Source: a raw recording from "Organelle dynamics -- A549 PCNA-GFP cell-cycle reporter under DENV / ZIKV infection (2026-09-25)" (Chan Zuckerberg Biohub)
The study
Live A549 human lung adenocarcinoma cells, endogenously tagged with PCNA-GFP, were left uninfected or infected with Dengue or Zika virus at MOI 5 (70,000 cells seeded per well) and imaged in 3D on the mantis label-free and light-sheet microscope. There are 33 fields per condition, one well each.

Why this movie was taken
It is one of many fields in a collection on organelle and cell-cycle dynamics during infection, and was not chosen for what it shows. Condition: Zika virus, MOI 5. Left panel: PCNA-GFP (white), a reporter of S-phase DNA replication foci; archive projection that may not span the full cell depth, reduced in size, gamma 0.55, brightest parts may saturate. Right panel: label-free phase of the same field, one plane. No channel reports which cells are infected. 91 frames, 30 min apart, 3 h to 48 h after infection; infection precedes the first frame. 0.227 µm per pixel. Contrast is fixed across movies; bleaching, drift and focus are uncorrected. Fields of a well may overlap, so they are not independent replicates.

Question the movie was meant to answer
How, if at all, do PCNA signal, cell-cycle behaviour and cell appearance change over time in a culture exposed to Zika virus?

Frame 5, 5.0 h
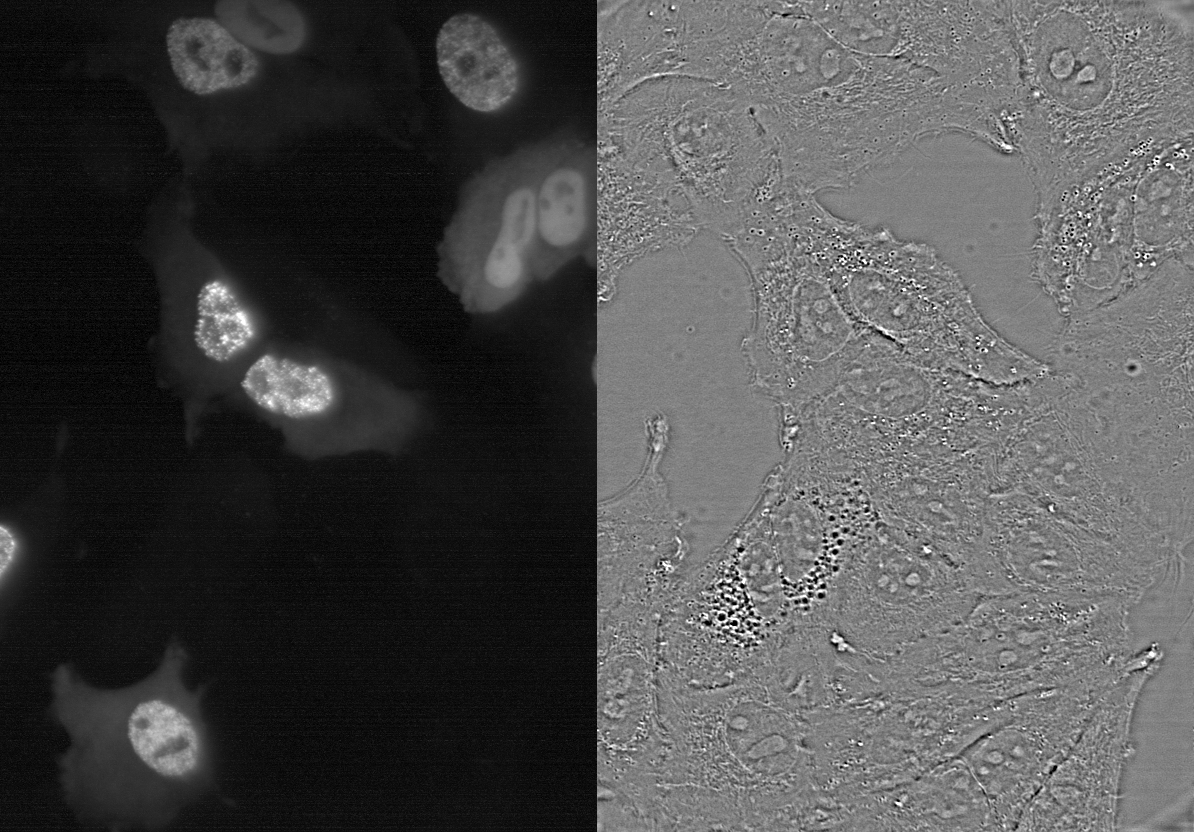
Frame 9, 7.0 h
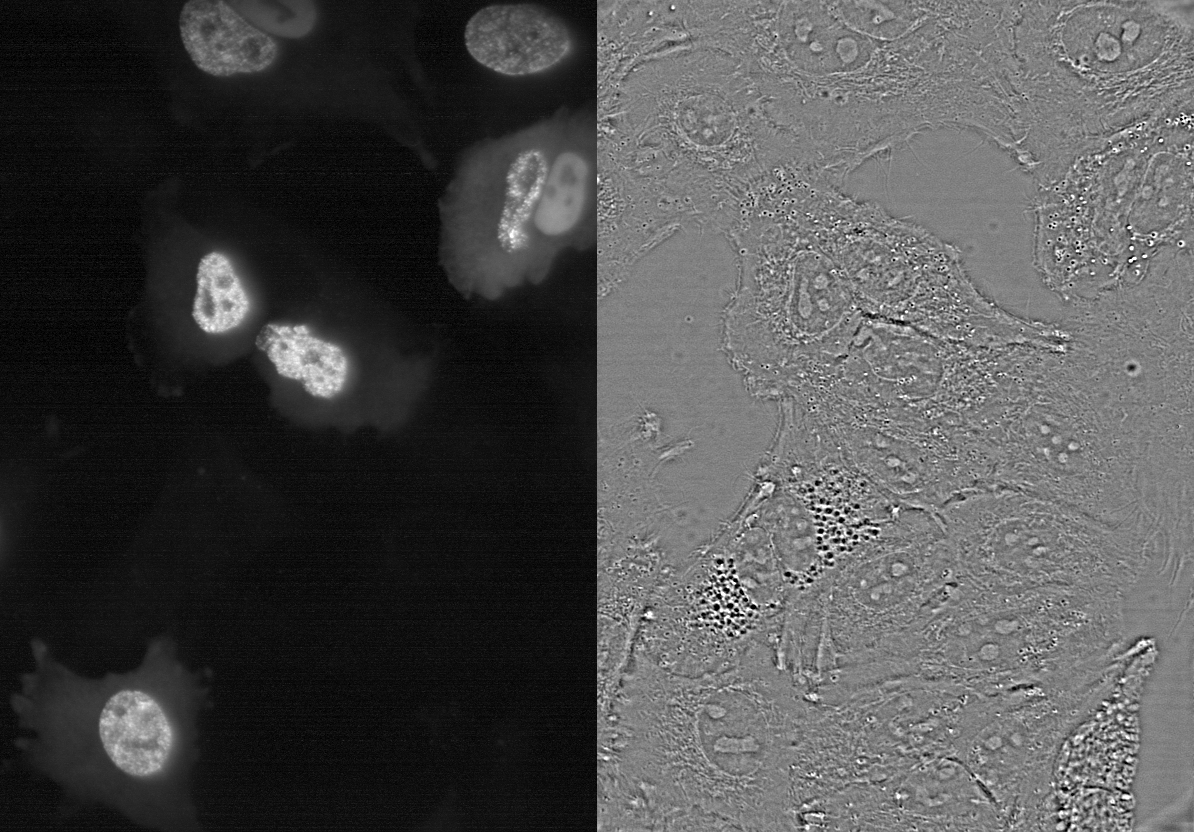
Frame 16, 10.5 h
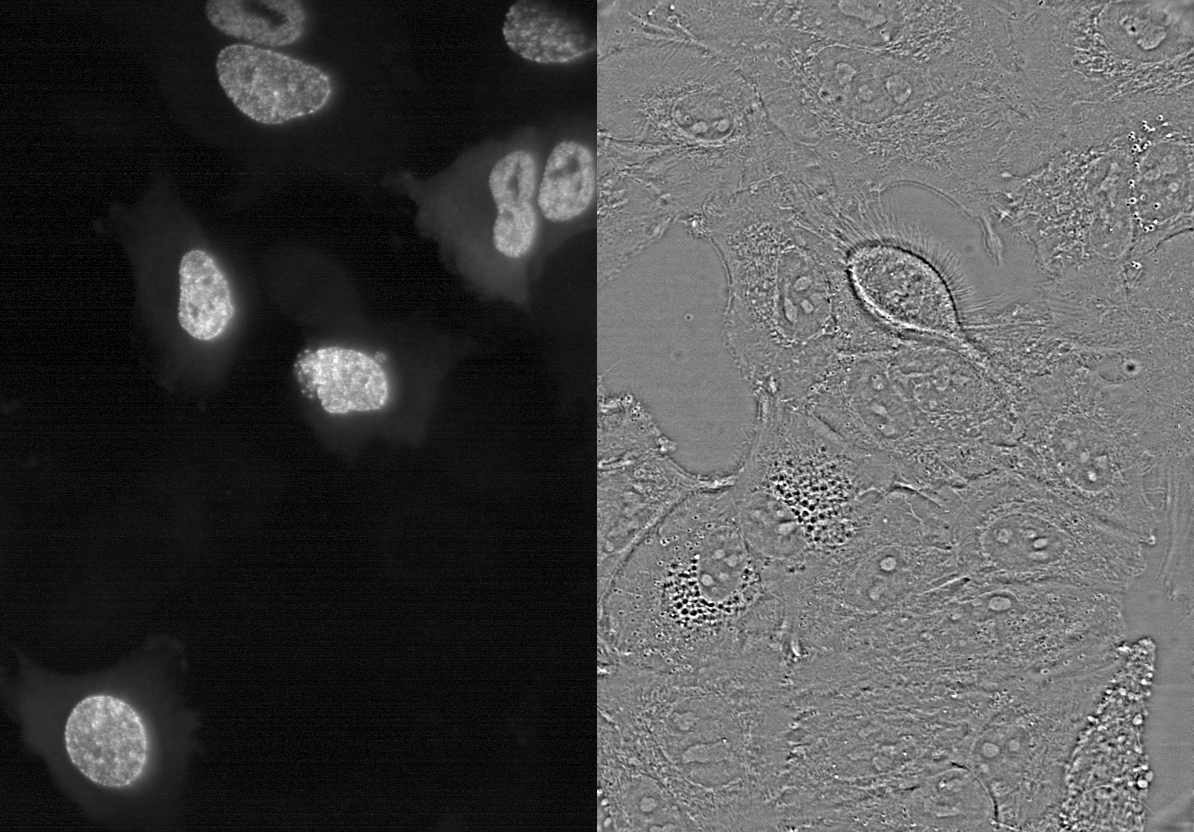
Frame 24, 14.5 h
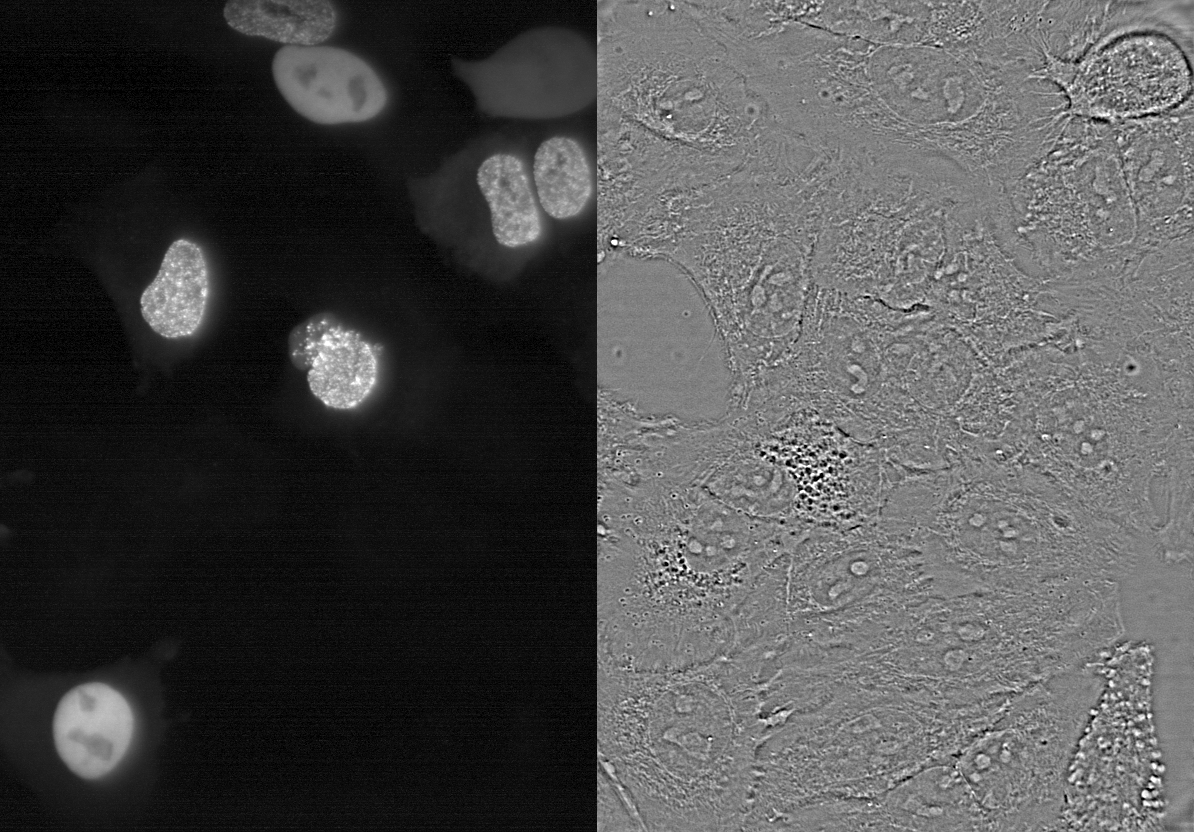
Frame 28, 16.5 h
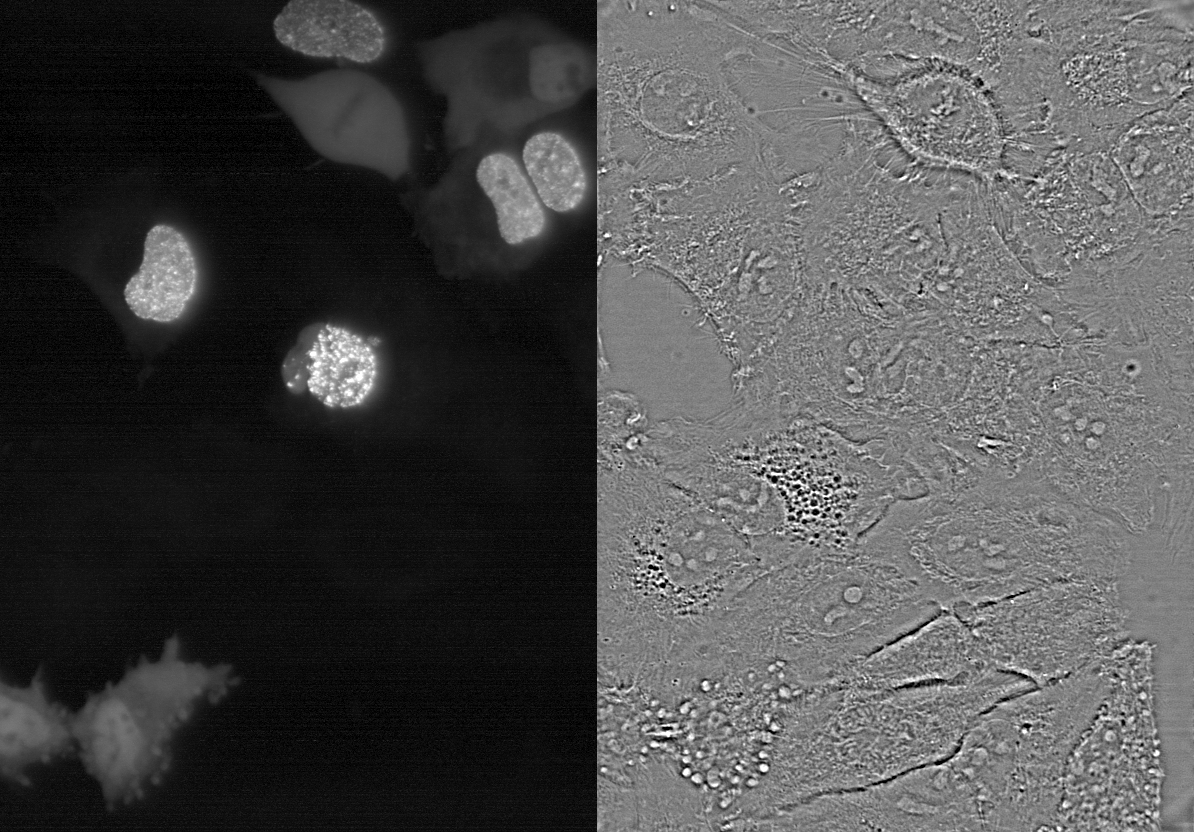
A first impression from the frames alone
The later a cell enters S phase, the longer its PCNA foci persist and the worse its fate. Seen in frames: the sisters enter at 5 h and lose foci at about 18 h and 19.5 h. The elongated right-edge nucleus runs from 7 h to about 22 h, and its neighbour from 8.5 h to about 25.5 h. The uppermost nucleus turns punctate between 7 and 10.5 h and loses most foci by 27.5 h. Apparent S phase therefore lengthens from about 13 h to about 17 h or more, and only one of the five (an early entrant) divides; the three latest entrants die. Cells already in S phase at 3 h divided soon after finishing. Established: S phase in cultured human cells is usually shorter than this. Inference: a cumulative insult, such as nucleotide or translation limits from viral RNA synthesis, or light dose, slows forks. Five nuclei are few, and the last entry and exit times are blurred by fine foci.

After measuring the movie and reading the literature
Later DNA copying not reliably slower after Zika
In one Zika-exposed field, four lung cells that could be timed copied their DNA for longer the later they began, but three cells in another Zika field and eleven uninfected cells did not follow that rule, so it is best read as chance variation among few cells.

The claim has two parts: cells that start copying DNA later after Zika exposure take longer, and they fare worse.

Seen: four of five cells can be timed. The 5 h sisters keep PCNA foci for 13 and 14 h, the nucleus entering at 8-8.5 h for 15-18 h depending on the rule, and the uppermost, entering at 9.0 h, for 18.5 h. The fifth, the elongated right-edge nucleus, dies at 23 h without a visible exit. The order is complete but rests on four cells; chance gives it about 1 time in 12.

Tests needed: repetition in infected fields, absence in uninfected ones, and infection status per cell. Infection cannot be read here. Repetition failed in the one testable Zika field: three nuclei entering at 4.5, 12.5 and 14 h took 10.5-11 h and both late entrants divided. Pooled, seven Zika nuclei give rho -0.02, although pooling fields with different baselines could hide a trend. Eleven uninfected nuclei took 12.5-17.5 h, mean 14.7, with no significant lengthening (slope 0.07 h per h). That last result does not refute a Zika-only effect, but it shows that most durations here are ordinary for this line, unlike the 7.2 h of HeLa. Uninfected entries began at 12 h or later, so early entrants have no exact match.

Fate: three of three later entrants die, as claimed, and earlier than the early pair. Yet the product of the early sister that entered mitosis also dies, giving 4 of 5, and in Zika 0191 daughters of cells that finished S early die from about 27-30 h onward. Time since exposure is the simpler reading (inferred).

A residual feature was found after looking. Uninfected nuclei (11 of 11) and tracked nuclei of Zika 0301 (3 of 3) end S phase with coarse bright foci. The left sister does not: it turns smooth between frames 30 and 31 and never divides in the following 30 h, while its sister shows strong late foci in the same frames. Its neighbour in the statistics is borderline, and the elongated nucleus may have died too soon. That leaves one clear case of four completed; two of four against none of eleven gives p=0.057. Texture margins are narrow and depend on the window.

The projection may miss part of the cell, so hidden late foci or a blurred fade are possible; my focus control failed. Saturation would mainly dull the brightest foci. Hydroxyurea in HeLa gives long S with blocked late foci, but here the long cell has late foci and the clearest atypical one has a 13 h S. Cause is untested. No source paper exists.

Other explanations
1. Cumulative viral insult slows late starters: about 0.12. For: concordant order here, no lengthening in 11 uninfected. Against: 2 of 2 late entrants in Zika 0301 finish in 10.5-11 h and divide.
2. Light dose lengthens S with time: about 0.05. Against: uninfected slope 0.07 h/h with entries up to 26 h (assumes equal exposure).
3. Fate follows time since exposure, not entry time: about 0.6 for the fate half. For: in Zika 0191, daughters of cells that finished S early die from about 27-30 h onward; the early right sister's product dies here too. Against: the elongated cell dies at 23 h, the early pair outlives the later three, and no survival fit is possible.
4. Projection, focus or blur distorts endpoints and hides late foci: about 0.3 for the residual finding. For: the archive projection may not span the cell, texture of the elongated nucleus fluctuates between frames 36 and 38, and the edge-sharpness control failed. Against: left-sister nucleoli are visible and its sister is sharp in the same frames.
5. Clonal or parental abnormality (right sister is lobed and blebbed): about 0.2.

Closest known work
Nearest opened: PMC3447815 (passages): live PCNA imaging in HeLa; S averages 7.2 h. Low-dose hydroxyurea extends S to 16-20 h with mid/late foci blocked. Same: long S and missing late pattern as a replication-stress signature. Differs: drug, HeLa, no virus; in our cells the longest S (uppermost, 18.5 h) does show late foci and the clearest missing pattern (left sister) has a 13 h S, so the two features do not go together as under hydroxyurea.
PMC5133962 (opened at passages): Zika raises gamma-H2AX foci and p53 in human neural progenitors at 24 h; fixed cells, no replication timing.
PMC9093132 (opened at passages): Zika, DNA damage and unscheduled mitosis in neural progenitors; not S length or PCNA pattern.
PMC5464964 (opened, no matching passage): endogenous PCNA as cell-cycle reporter; method only.
Not opened, abstract openings only: PMC11765805, PMC5364389.
Left as new: nothing established. No paper found measures S duration against entry time, or the late-S PCNA pattern, in Zika-exposed cells, but the trend did not repeat.

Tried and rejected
Whole-field segmentation split nuclei; replaced by hand-seeded tracks. The first uppermost-nucleus track drifted onto a neighbour before frame 28 and was redone. Single-threshold rules failed for several control and Zika nuclei (mid-S dips, tracks ending soon after exit), so frame-by-frame calls by eye, not blinded, set the durations. Track D8C is invalid after exit (overlap). Edge sharpness was contaminated by foci and is no focus control. Nuclear/cytoplasmic ratio after mitosis: one nucleus, unreliable control sampling, not used.
Measurements against the residual finding: late/mid texture depends on the window. A check gives left sister 1.23, elongated 1.03, neighbour 1.24, uppermost 1.51; a check gives 0.98, 1.03, 0.50 and 1.07, so the uppermost, which shows late foci by eye, is not separated there. The neighbour's 0.50 is low because the window falls after its fade. Left-sister and neighbour peaks (0.143, 0.141) are close to the lowest Zika 0301 value (0.157) and lowest uninfected value (0.168). Mid-S cells already replicating at 3 h in this field and in 0191 also reached coarse late foci.

